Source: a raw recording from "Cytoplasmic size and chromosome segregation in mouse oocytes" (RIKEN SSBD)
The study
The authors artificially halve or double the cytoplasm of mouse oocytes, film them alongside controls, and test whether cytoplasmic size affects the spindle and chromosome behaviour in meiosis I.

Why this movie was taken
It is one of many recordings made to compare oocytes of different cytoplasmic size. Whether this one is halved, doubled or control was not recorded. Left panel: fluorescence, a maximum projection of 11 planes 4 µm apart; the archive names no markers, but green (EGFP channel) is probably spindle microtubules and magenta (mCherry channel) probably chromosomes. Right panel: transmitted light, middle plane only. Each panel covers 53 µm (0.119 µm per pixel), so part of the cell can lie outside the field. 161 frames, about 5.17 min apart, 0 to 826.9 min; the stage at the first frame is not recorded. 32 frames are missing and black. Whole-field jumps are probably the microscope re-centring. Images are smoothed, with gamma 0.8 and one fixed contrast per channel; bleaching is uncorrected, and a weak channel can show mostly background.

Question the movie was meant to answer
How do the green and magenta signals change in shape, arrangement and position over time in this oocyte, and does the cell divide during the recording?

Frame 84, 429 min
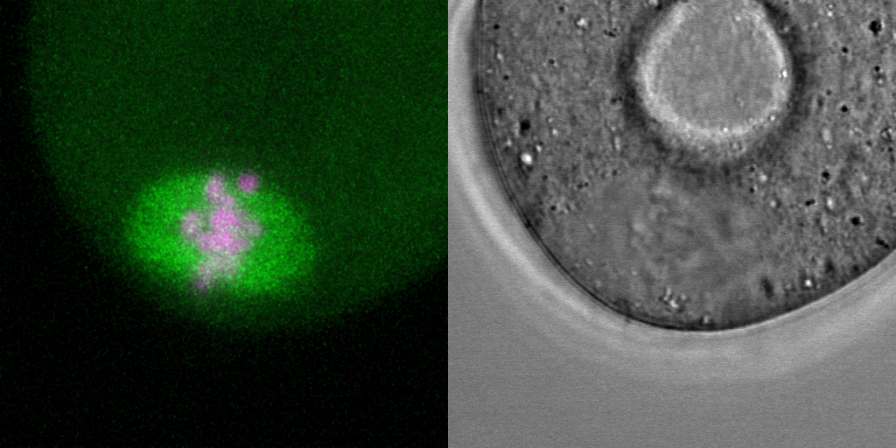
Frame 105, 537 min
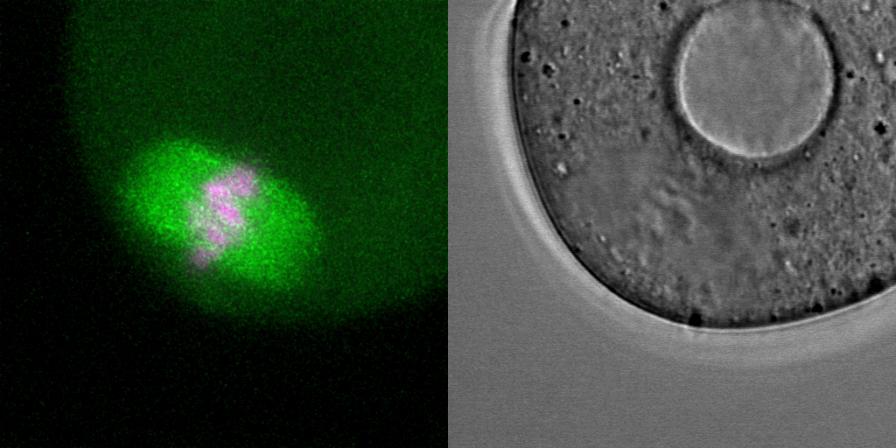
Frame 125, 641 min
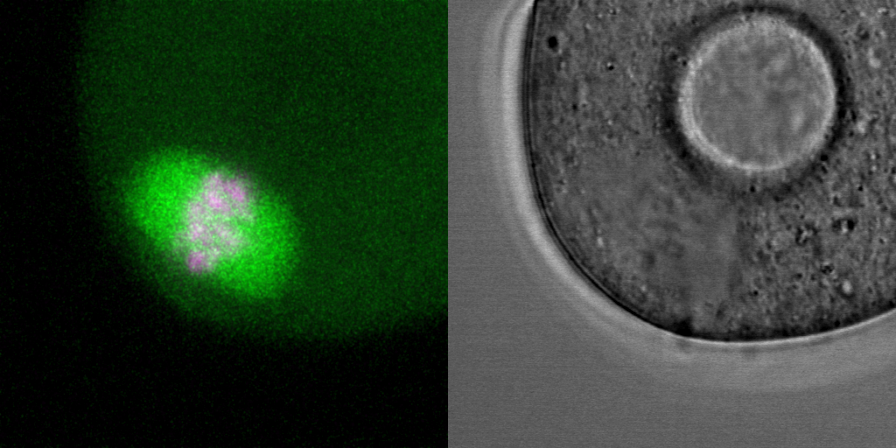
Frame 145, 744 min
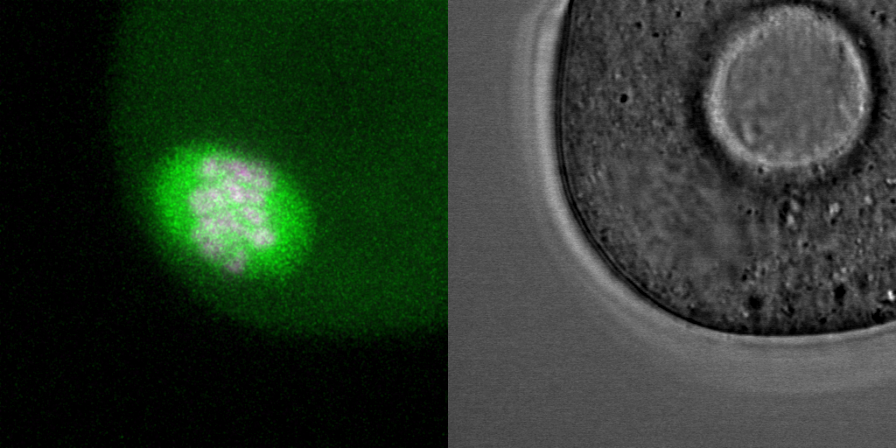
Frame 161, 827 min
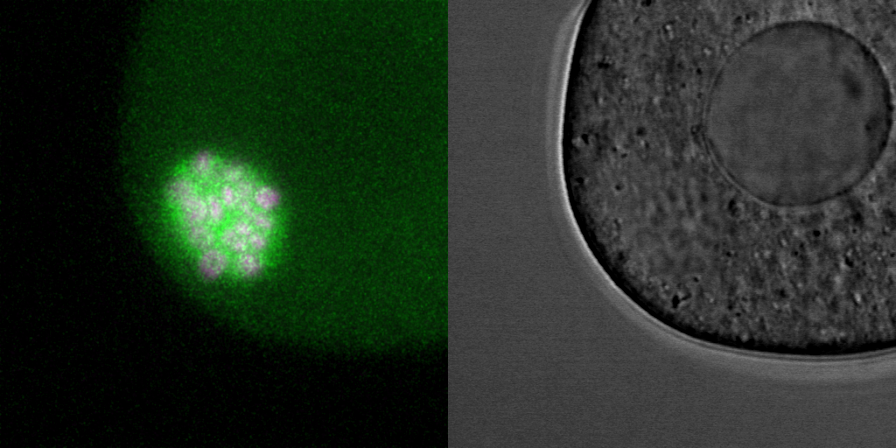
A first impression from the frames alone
The end-on turn could hide a depth-wise homologue separation, so the no-anaphase verdict is weakest here. Seen: from 589 min the plate opens, the apparent spindle length drops to 17-18 µm, and by 827 min many lumps fill a disc. Inference: if the axis points toward the viewer, two separating chromosome sets would overlap in a maximum projection, and a polar body above or below would be hard to see in a single transmitted-light plane. Failure to see two groups is therefore strong evidence up to about 574 min but weak at the end. Persistence of one wide microtubule disc without a midzone still favours metaphase.

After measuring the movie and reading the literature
Tilting spindle, probably not a hidden division
In the last four hours of one movie, a mouse egg cell's spindle appears to shorten while its chromosomes spread into a disc; this most likely shows one chromosome layer tipping towards the viewer, though a separation starting in about the last half hour cannot be excluded without the depth images.

The test that would settle this, chromosome signal against depth, could not be run: the archive copy holds only the projection. The maximum projection could itself produce the ambiguity, because it merges anything stacked in depth.

The opening is real in this one oocyte. From frame 115 to 161 projected spindle length falls from 22.3 to 15.1 µm at constant width, while chromosome spread along the axis grows from 6.8 to 11.6 µm. A single rigid plate tilting to about 61 degrees fits this with rms 0.5 µm. That is oblique, not end-on. True shortening cannot be separated from tilt.

Time is the stronger argument. The disc persists for 171 min (frames 128-161), and 0 of 24 readable frames show the narrowed microtubule mass that marks late anaphase. The same rule detects division in 2 of 2 dividing controls (16 of 70 and 18 of 85 frames) and in 0 of 116 frames of L9. Published anaphase I takes about 25 min and ends in clumped chromosomes with a narrow midzone (PMC6168559). The same oocyte's plate also opened at frames 76-83 and then largely closed without dividing.

Several measurements cut the other way. In 2 of 2 dividing oocytes the plate also opened before separation. Overlaying the two real anaphase sets of L14 gave only 12-24 peaks, so the proposed count of 20 against 40 would not decide it in a projection. My first fit, which returned zero separation, assumed a constant separation and is withdrawn. Allowing a late onset gives a small positive separation, 1.3-2.0 µm, and 3.6-6.1 µm if the plate is held at 10 µm, with worse fits. An unequal plate or slight spreading explains 1-2 µm equally well, but geometry does not exclude separation at the end.

So the first reader is partly right. The no-anaphase verdict rests on good evidence well past 574 min, because an onset before about frame 156 should have shown telophase within the recording. It is weak only for roughly the last 25 min. I put undivided meiosis I with a tilting spindle at about 86% and any hidden separation at about 7%.

Why the oocyte did not divide is untested, and the treatment was not recorded, so nothing follows about cell size. Non-division is ordinary: 12% of untreated mouse oocytes in PMC6770151 extruded no polar body. The source paper was not available (abstract only). A same-laboratory paper scored anaphase by abrupt rearrangement followed by cytokinesis, which is not seen here. This is a caution about projections, not a biological finding.

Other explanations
Hidden homologue separation, about 7% overall, mostly an onset after about frame 156. For: late-onset fits above; L14 sets overlaid 4.8 µm apart give 24 peaks, 116 µm², 1.16 µm, close to frames 159-161 (20-21 peaks, 122-124 µm², 1.19 µm); a longer anaphase spindle would hide more (10 µm would project to 2.8-3.9 µm). Against: an earlier onset should have given clumps and a midzone within the recording, seen in 0 of 24 frames; no jump in spread.
Real spindle shortening or deterioration with the plate spreading, about 6% alone, and possibly combined with tilt. For: length and tilt are degenerate without depth; the vacuole changes late. Against: constant width; the length-spread correlation of -0.97 fits rotation, though shortening with spreading could give it too.
Drift, focus, bleaching or blank frames as the whole cause, about 1%. Against: shape measures ignore field jumps; saturation under 0.1%. Peak magenta does fall from about 200 to 175, so bleaching or spreading affects brightness, but not the smooth shape change.

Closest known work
Nearest opened: PMC6168559 (passages), live anaphase I in mouse oocytes, timed and described. Same event and similar markers; differs in not treating a tilted spindle that fails to divide. Nothing biological is left as new, only a caution about this movie's projection.
PMC6770151 (passages opened): 88% of untreated mouse oocytes extruded a polar body in a 16 h recording, 0% with proTAME. Same outcome (no division); differs in the drug block.
PMC7253481 (passages opened): Kitajima laboratory, 11 sections every 4 µm, Z-projections, anaphase scored by abrupt spindle rearrangement then cytokinesis. Same imaging design; different subject.
PMC12800424 (passages opened): mouse embryos with altered cytoplasm-to-DNA ratio; different stage.
PMC8448345 (abstract in search only): spindle rotation at meiosis II; different stage.

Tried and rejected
- Constant-separation fit returning 0.0 µm: withdrawn as evidence; the onset model in a check replaces it. Injected separations of 2, 5 and 10 µm shift its estimate by those amounts, but only with spindle length held fixed, which real anaphase would not do.
- Body count as decisive: rejected. L14 overlays give 12-24 peaks, synthetic 90-degree overlap 18. The synthetic model missed real areas and texture.
- Magenta area as a sign of separation: rejected; the same oocyte's prometaphase reaches 117 µm².
- The wide-spread rule (over 15 µm) is blind to separation in depth; only the narrow-midzone rule was used for that.
- Green brightness relative to cytoplasm rises 5.6 to 6.9, against 6.2 to 13.2 (L14) and 11.6 to over 30 (L29, partly because its cytoplasm dims): supporting only.
- Cell-edge fits (rms about 0.5 µm) cover only the visible arc; a polar body above, below or outside the field is not excluded.

